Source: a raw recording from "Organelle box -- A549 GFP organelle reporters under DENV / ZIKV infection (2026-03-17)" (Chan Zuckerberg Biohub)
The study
Live human A549 lung adenocarcinoma cells, each well carrying one GFP-tagged organelle marker, were imaged on a spinning-disk confocal every 6 h in two uninfected wells, a Dengue virus well and a Zika virus well.

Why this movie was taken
It is one of 18 uninfected control fields (wells A3 and B3) filmed with the ACTB marker, for comparison with 9 Dengue and 8 Zika fields. This field is from well B3; no virus was added. Left panel: GFP-tagged ACTB (actin cytoskeleton), a maximum projection that may not span the whole cell depth. Right panel: label-free phase of the same field, one plane, reconstructed from brightfield. There is no nuclear, membrane or infection channel. Four frames, at 0, 6, 12 and 18 h after the first; later frames had no cells in focus and were cut. Scale 0.353 µm per pixel. GFP is shown at fixed contrast with gamma 0.7, so the brightest parts can saturate; bleaching, drift and focus are uncorrected. Cells can move, divide or detach unseen between frames, and fields of one well may overlap. The field was not chosen for any event.

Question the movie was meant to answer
Without virus, how do cell number, shape, arrangement and GFP-ACTB signal compare from frame to frame, if they differ at all?

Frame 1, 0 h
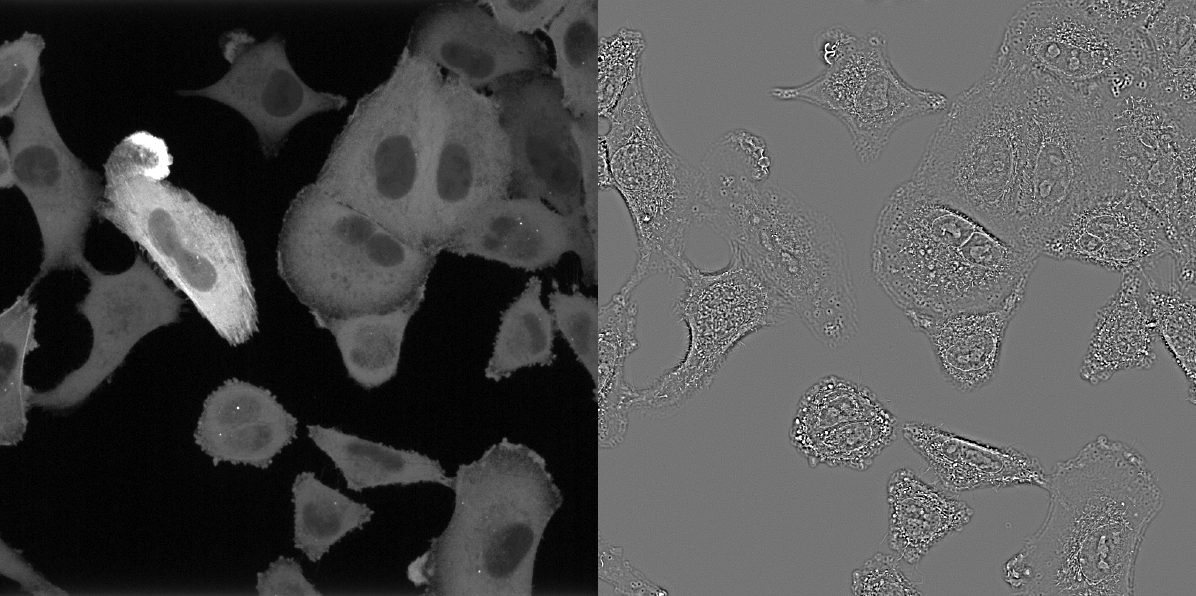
These A549 lung carcinoma cells are attached, spread and crawling-shaped at sub-confluent density, in clusters and singly, covering about half of the substrate, as expected of an uninfected, mostly interphase population. GFP-ACTB reports both soluble actin monomers and filaments. Cells constantly exchange the two: polymerization at the edge pushes out lamellipodia and spikes, while myosin-bound bundles anchored at adhesions pull and hold shape. In most cells here the diffuse cytoplasmic signal dominates, probably the monomer pool plus filaments too fine to resolve, and nuclei stand out as dimmer ovals because they hold less tagged actin.

One cell differs sharply. It carries far more GFP-ACTB than its neighbours, with parallel stress fibres along its long axis, fine spikes at its sides and an intensely bright, folded lobe at one end, probably a ruffle, although a rounded cell or fragment lying against it is possible. Its brightness more likely reflects higher reporter expression than more total actin. Its nucleus is elongated and waisted, which alone does not indicate division. The broad round-edged cell of the large cluster probably contains two nuclei, whereas the compact round patch below the clusters is crossed by a seam between its two nuclei, in GFP-ACTB and in phase, so it may be two sister cells. No cell is clearly in mitosis, though one spread cell beside the bright one shows no distinct nuclear outline.

The actin baseline without virus is therefore uneven from cell to cell, which matters when judging Dengue and Zika effects.

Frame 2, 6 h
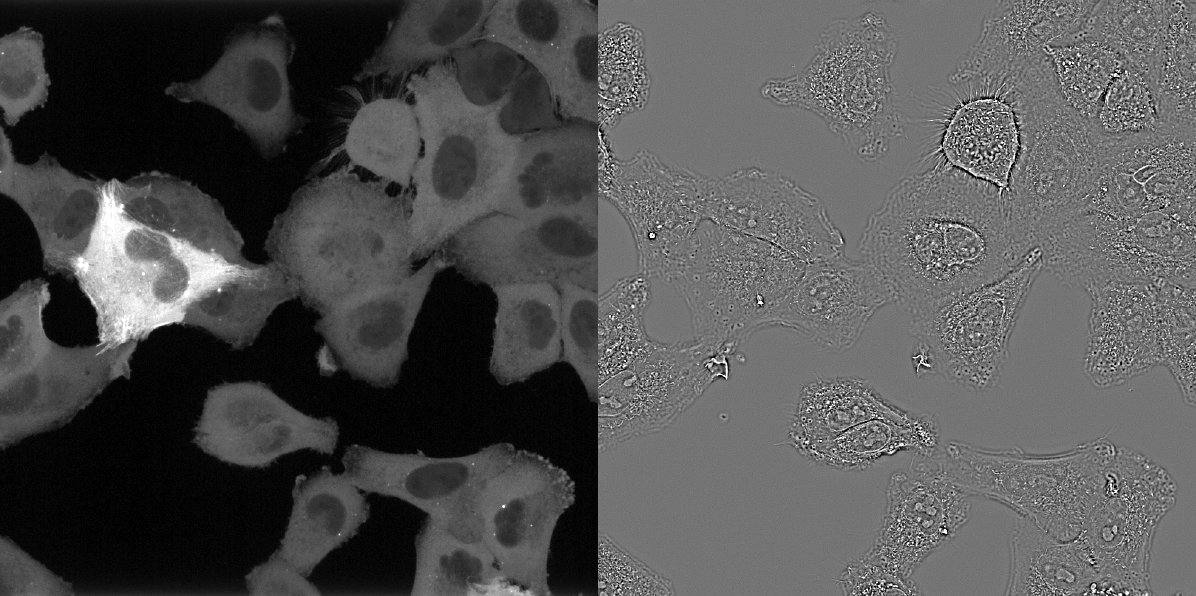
The population has probably begun adding cells by division, and one cell has probably entered mitosis. Nuclei in view rise from about 24 to a little over 30. Beside the large cluster, where a broad flat cell lay at 0 h, a cell is now rounded to about 26 µm and trails radial retraction fibres, thin actin-rich tethers left at old adhesion sites, which mitotic cells form as they dismantle focal adhesions (PMC9106588). GFP-ACTB fills it without a dim nuclear oval, as expected once the nuclear envelope breaks down and actin mixes through. Chromatin is unlabelled, so early detachment is not excluded.

Elsewhere, divisions may already have finished unseen. Two compact, weakly expressing cells now abut at the top of the large cluster, near where one broad weak cell lay. In the lower group, two lobed nuclei flank a cell border where one smooth nucleus was, and two flat cells now flank the bright cell. Migration could explain any of these.

The strongly expressing cell has changed from a spindle to a many-cornered shape. Its actin bundles converge on several corners, suggesting that adhesions there share the myosin pull, and its waisted nucleus has bent. Its bright end lobe is gone, which fits a transient ruffle, though a fragment could have detached. A second very bright cell now enters at the lower edge. The compact two-nucleus patch keeps its internal seam and has drawn out a tail. Most cells' GFP-ACTB remains similarly diffuse.

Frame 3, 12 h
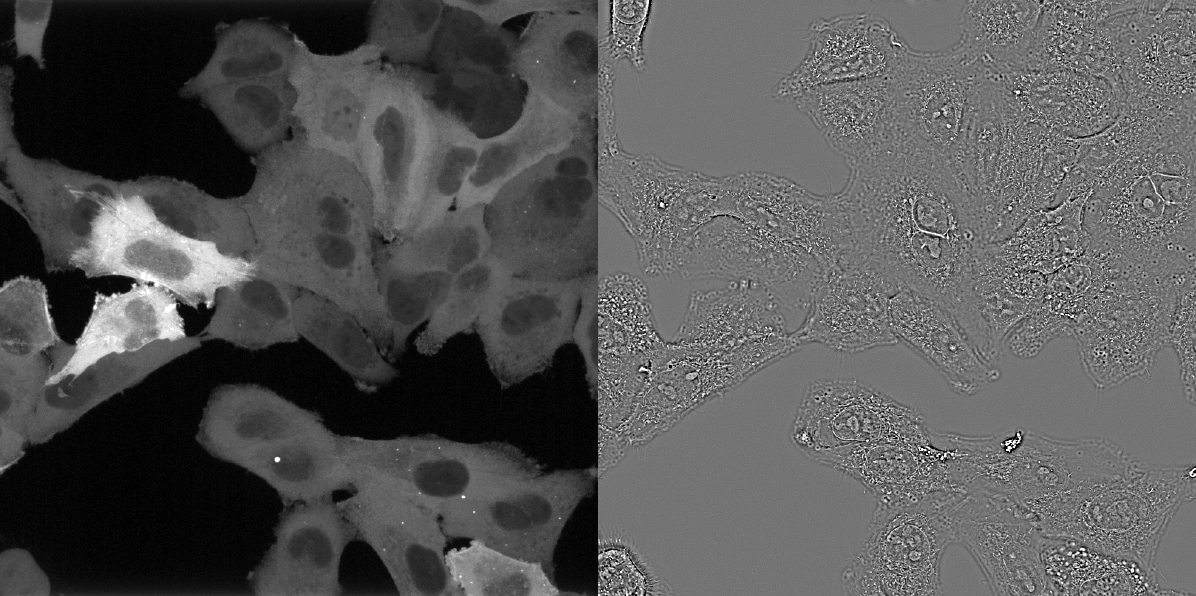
The population has probably gained cells through division while closing its gaps. Nuclei in view reach about 37, and cells cover about 65% of the substrate, up from 55%. Two strongly GFP-ACTB-expressing cells now lie side by side where there was one. Together they carry only about a tenth more reporter signal than the single bright cell did, which fits one cell's GFP-ACTB being shared between two daughters better than a second bright cell arriving. Mitosis itself fell between frames and saturation blurs the sum, so this remains inference. One of the pair has a smooth oval nucleus, the other a lobed one. The long converging bundles have given way to diffuse signal with short edge spikes, as expected if cells dismantle stress fibres to round up and rebuild them on respreading.

The rounded cell is gone. It and its neighbour were slightly brighter than the cells around them, and flat cells of that same brightness now hold four nuclei in their place. The simplest reading is that the rounded cell completed mitosis and respread and that its neighbour divided too, but lineage is unproven. The formerly solitary upper cell is now an adjoining pair, also probably daughters. Spreading cells have joined the central clusters, the lower-edge bright cell extends further into the field, and most cells retain diffuse GFP-ACTB.

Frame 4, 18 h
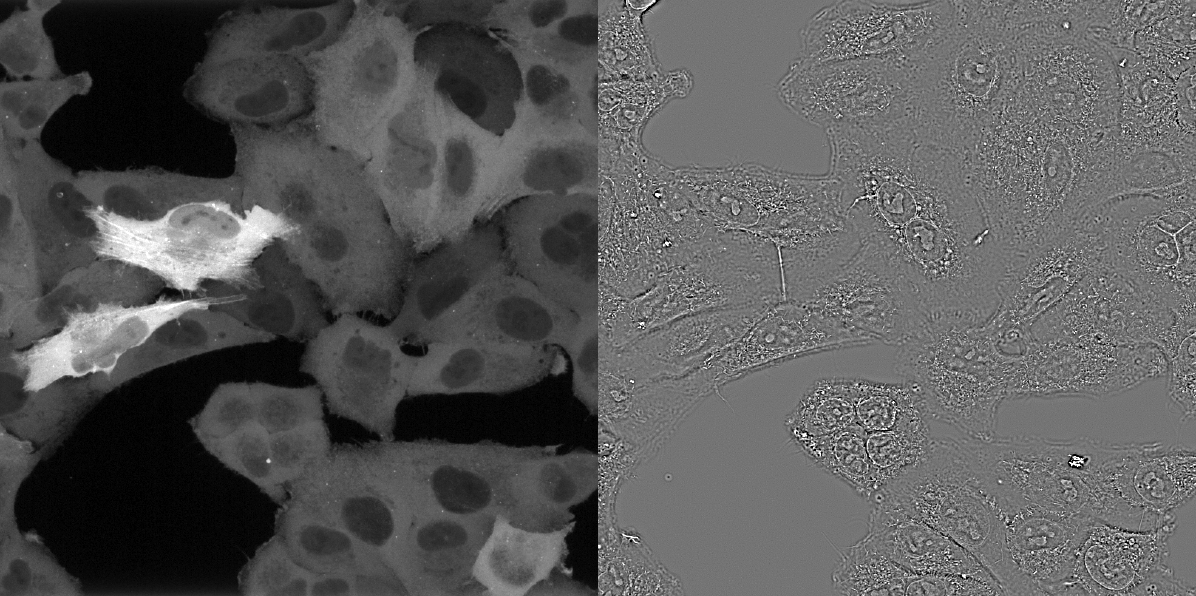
The bright pair has respread and rebuilt contractile actin. The upper cell is broader, with parallel GFP-ACTB bundles ending in spiky margins and its nucleus pushed toward one side. The lower cell has elongated into a spindle with a thin, bundle-filled extension, probably held taut by a distant adhesion. This fits post-mitotic recovery but also ordinary migration. The lower nucleus remains lobed, with small bulges or separate micronuclei that could reflect imperfect chromosome segregation, though unlabelled chromatin cannot prove it.

In the lower group, the compact patch that held two nuclei now holds four, and GFP-ACTB seams run between them, matched by dark lines in phase. The seams look like cell borders, so four small cells are more likely than one cell with four nuclei. Since a seam already separated the two earlier nuclei, the simplest reading is that two sister cells each divided within these six hours, close together as sisters often do. Division itself was not caught, so neighbours crowding in is not excluded.

Cells now touch across the gap between the central and lower clusters, and others push into the upper gap, so cells cover about three quarters of the substrate and nuclei in view number about 45. Without virus, the population keeps dividing, probably, and packing more closely. Most cells keep diffuse GFP-ACTB, with no widespread rounding or actin collapse, despite strong cell-to-cell variation.

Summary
A549 cells keep actin cycling between monomers and filaments: edge polymerization spreads them, myosin-loaded bundles hold their shape, and both are dismantled for mitosis and rebuilt afterwards. At 0 h the cells were in clusters or solitary, mostly with diffuse GFP-ACTB. One very bright cell carried parallel stress fibres and a probable ruffle. By 6 h its bundles converged on several corners, new adjoining pairs had appeared, and a rounded cell with retraction fibres and no dim nucleus was probably in mitosis. By 12 h that rounded cell was gone, and four nuclei lay where it and its neighbour had been. The upper solitary cell had become a pair, and two bright cells with few long bundles lay where one had been, together carrying little more reporter than it had. These are probable divisions, although none was caught between rounding and respreading. By 18 h the bright pair had respread and rebuilt bundles, cells touched across former gaps, and a patch of two nuclei had become four separated by seams. Growth and spreading thus closed much, but not all, of the open substrate without widespread actin collapse.

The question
The movie answers this partly. Nuclei in view, counted by eye, rise from about 24 at 0 h to a little over 30, about 37 and about 45 at 18 h. Published doubling times for untreated A549 are about 22 to 24 h (PMC1368995, PMC7781920), which alone would give about 40 to 42, so division could account for most of the rise; migration across the field edge is not excluded, and multinucleate cells make cell counts lower. Arrangement changes clearly: cells cover about 49, 55, 65 and 76% of the field, and separate clusters become joined sheets. Shapes vary throughout, with fewer isolated cells later and one clearly rounded cell, at 6 h. GFP-ACTB stays mostly diffuse, and its median display level within cells is nearly constant. Very bright cells go from one at 0 h to that cell plus one entering at the lower edge at 6 h, then a pair plus the lower-edge cell at 12 and 18 h. One field, six-hour gaps, saturation and a partial-depth projection prevent firm rates or actin amounts.

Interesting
1. Paired nuclei persist in the large central cell from 0 to 18 h within one continuous cytoplasm, and a cell at its far side shows a cluster of several nuclei or lobes at 6, 12 and 18 h. This could mean earlier failed cytokinesis or missegregation. The compact two-nucleus patch is different: seams divide it, and it becomes four, probably four small cells. Confidence is moderate for each. Membrane and DNA dyes with 10-minute imaging would test it.

2. The lower bright cell has a lobed nucleus at 12 and 18 h, and its presumed parent's nucleus was waisted and bent. Missegregation, an inherited abnormality or squeezing by actin bundles could explain this. Confidence is moderate for the shape and low for the cause. H2B imaging, lamin staining and myosin inhibition would separate these.

3. The brightest cells also show the clearest stress fibres. High GFP-ACTB could promote bundling, or simply make bundles visible. In rat fibroblasts, YFP-actin gave more pronounced stress fibres than in untransfected neighbours (PMC3151273), so a reporter effect is plausible, but the cause here is unresolved. Comparing phalloidin and total actin across sorted low and high expressers, and with untagged cells, would decide.

